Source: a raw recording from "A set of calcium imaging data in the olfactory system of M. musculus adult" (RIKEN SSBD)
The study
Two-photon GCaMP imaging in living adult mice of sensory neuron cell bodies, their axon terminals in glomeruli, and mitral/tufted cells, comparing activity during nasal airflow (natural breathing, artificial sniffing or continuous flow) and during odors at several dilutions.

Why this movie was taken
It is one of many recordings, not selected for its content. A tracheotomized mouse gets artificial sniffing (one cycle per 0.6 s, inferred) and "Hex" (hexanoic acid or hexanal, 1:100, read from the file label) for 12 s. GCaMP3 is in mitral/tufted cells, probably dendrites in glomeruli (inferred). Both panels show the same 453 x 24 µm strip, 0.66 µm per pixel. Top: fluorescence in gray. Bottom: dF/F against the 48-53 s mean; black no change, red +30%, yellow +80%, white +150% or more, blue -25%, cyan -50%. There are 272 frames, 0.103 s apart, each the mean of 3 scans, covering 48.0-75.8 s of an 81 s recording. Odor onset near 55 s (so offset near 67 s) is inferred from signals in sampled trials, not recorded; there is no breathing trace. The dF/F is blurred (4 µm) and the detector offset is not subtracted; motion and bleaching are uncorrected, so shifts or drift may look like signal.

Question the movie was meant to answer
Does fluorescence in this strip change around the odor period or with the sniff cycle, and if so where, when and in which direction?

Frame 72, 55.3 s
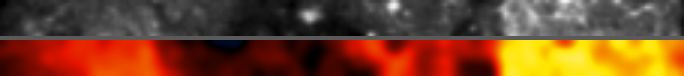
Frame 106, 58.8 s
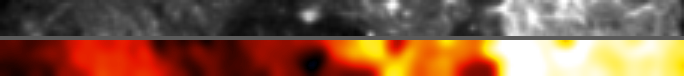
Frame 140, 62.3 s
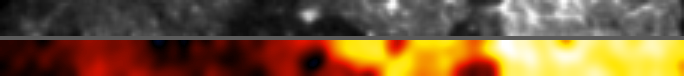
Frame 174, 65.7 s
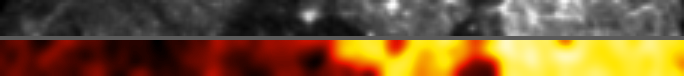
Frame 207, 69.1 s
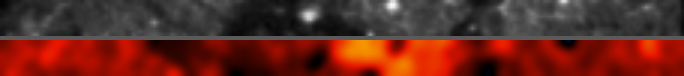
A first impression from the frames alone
A glomerular zone moves from in-phase to anti-phase with the sniff during one odor presentation. Before odor the two flanks pulsed within about 30 ms of each other. The strongest flank's lag is about 0.2 s by 58-59 s, 0.26-0.28 s by 62 s and 0.3 s by 65.7 s, half a 0.6 s sniff. Response size alone does not explain this. Late in odor the middle neuropil swings at a similar level (about 60-90% versus 70-110%) yet lagged the first zone by only about 70 ms when measured near 62 s. The flank's pulses also grow while its mean falls. Mitral/tufted sniff phase is known to depend on odor and strength, but a gradual slide to opposition under a constant odor is less expected. One guess is two opposed components, a shrinking early excitation and a growing late excitation or inhalation-locked inhibition. Their sum would flip sign through an amplitude minimum, whereas a pure delay would slide at constant amplitude. The earlier notes report the shift in all four trials of this field.

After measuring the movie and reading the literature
One bulb zone drifts out of step with sniffing
In four of four trials from one field, a strongly odor-driven zone of a mouse's olfactory bulb slid from pulsing in step with a neighbouring zone to pulsing roughly opposite to it during a 12-second odor, and stayed so for the roughly 7 to 8 seconds recorded afterwards; the cause is untested.

Untestable here, and said first: airflow, odor timing, blank, other odors, sensory terminals and GABA block are all missing, so the cause is open. All data are one field, presumably one mouse, four trials.

Seen: neighbouring glomerular zones pulse once per 0.6 s artificial sniff. Before odor the strongest zone (R) and the first zone (L) pulse together, lag 0.012-0.032 s. In 4 of 4 trials the lag is 0.13-0.15 s at 56.8 s and 0.28-0.32 s at 65.8 s, half a sniff; most of the slide is over by 61 s. The middle neuropil stays at 0.05-0.10 s during odor, though after odor it is too weak to judge and in trial 6 may briefly shift.

Two limits. Half a cycle holds only against L, which itself seems to advance by about 0.07 s; against the far-left zone the late lag is about 0.2 s, a third of a cycle. Each zone's absolute shift depends on the assumed clock, the relative lag hardly does.

The shift outlasts the odor: 0.33-0.38 s through the last windows, 4 of 4 trials. R's mean by then is within 1% of pre-odor in 2 of 4, below in 1 and 12% above in 1. L's pulses are also reduced, so the reference is not unchanged. Still, equal mean with opposite phase argues against a lag that simply follows brightness or saturation. A first-order calcium filter adds at most 0.15 s, less than the change.

Could processing make it? Three-scan averaging recovers simulated lags within 0.007 s. Clipped pixels, motion and trend leakage are too small, though the trend can bias the 56.8 s value by 0.04 s. Pulse growth could be release from saturation, so I do not rely on it.

The note's mechanism is partly supported. Exactly opposed components tied to the pre-odor phase leave 60-79% of power unexplained and no null occurs, only a shallow low near 57 s. Components less than half a cycle apart, or lengthening latency, fit; the fit is weak evidence. Inferred: early excitation adapts or meets inhalation-locked inhibition, leaving a late component; residual odor could supply the tail.

Nearest opened paper, PMC4672005: repeated sampling delays mitral/tufted responses by 4-24 ms. PMC8059884 shows drive changing across inhalations by glomerulus. Left as new are the size, the single-zone slide and its persistence. The source paper could not be read and may plot it. I call it a new, unusually large case of a known kind.

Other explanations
(1) Lag tracking mean fluorescence or saturation: against it, at means within 1% of pre the lag is 0.35-0.36 s in 2 of 2 such trials, versus 0.012-0.024 before; hyperbolic saturation inversion changes fixed-clock lags by <=0.02 s (detector offset unknown). ~5%.
(2) Slow kinetics: a first-order filter adds at most 0.15 s; relative change by the end of odor is 0.27-0.31 s. Equal-tau deconvolution leaves lag unchanged, which is expected mathematically and is not an independent test. Zone-specific, history-dependent clearance could contribute part. ~5%.
(3) Motion, averaging, clipping, trend leakage: tested, too small. ~2%.
(4) Adaptation lengthens latency of a single response: fits the missing null and the direction in PMC4672005, but is about tenfold larger. ~30%.
(5) Residual odor in tubing or mucus: could give the post-odor tail; falling amplitude fits, trial 9's sub-baseline mean with unchanged lag fits poorly. ~35% for the tail.
(6) Growth of pulses as release from saturation: open. With an assumed ceiling of 0.9 display units trial 8 growth becomes a fall, 0.235 to 0.151.
(7) Airflow or odor delivery changing during the pulse: L and M do not move with R, yet L advances; no airflow trace, so not excluded as a contributor. ~10%.

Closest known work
Nearest: PMC4672005 (opened). Awake-mouse mitral/tufted spikes: by the seventh sniff excitatory responses are delayed, median 4.1 ms (15-24 ms for sharp ones). Same: repeated sampling delays output. Left as new: a shift of about 0.15-0.3 s in one zone over about 20 sniffs, glomerulus-specific, persisting after odor.
PMC8059884 (opened): glutamate drive adapts, facilitates or is suppressed over successive inhalations by glomerulus and concentration (hexanoic acid an example); no within-odor phase reversal in passages read.
PMC6597857 (opened): artificial inhalation, inhalation-linked suppression in some mitral/tufted cells; single-inhalation averages.
PMC7378796 (opened): sniff phase differs by cell type; no slide in passages read.
PMC6397952 (opened): dependence on previous sniff's concentration.
PMC3027679, PMC3610170, PMC10957668: opened, no phase slide in passages read.
PMC4585128 (abstract only): prolonged odor reduces later responses via reduced input; amplitude.

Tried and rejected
Clipped pixels, saturation inversion, trend leakage, spot motion, sub-zone mixing, 3-scan averaging: none removes the lag. Exactly opposed components tied to the pre-odor phase: rejected. Onset latency: 0.1 s sampling too coarse. Absolute per-zone shifts: clock-dependent. Equal-tau deconvolution: uninformative. Searches for odor afterimage or phase reversal: no direct match. My first draft said mean and amplitude return to pre-odor values; true of trial 8, not of all four, now narrowed.

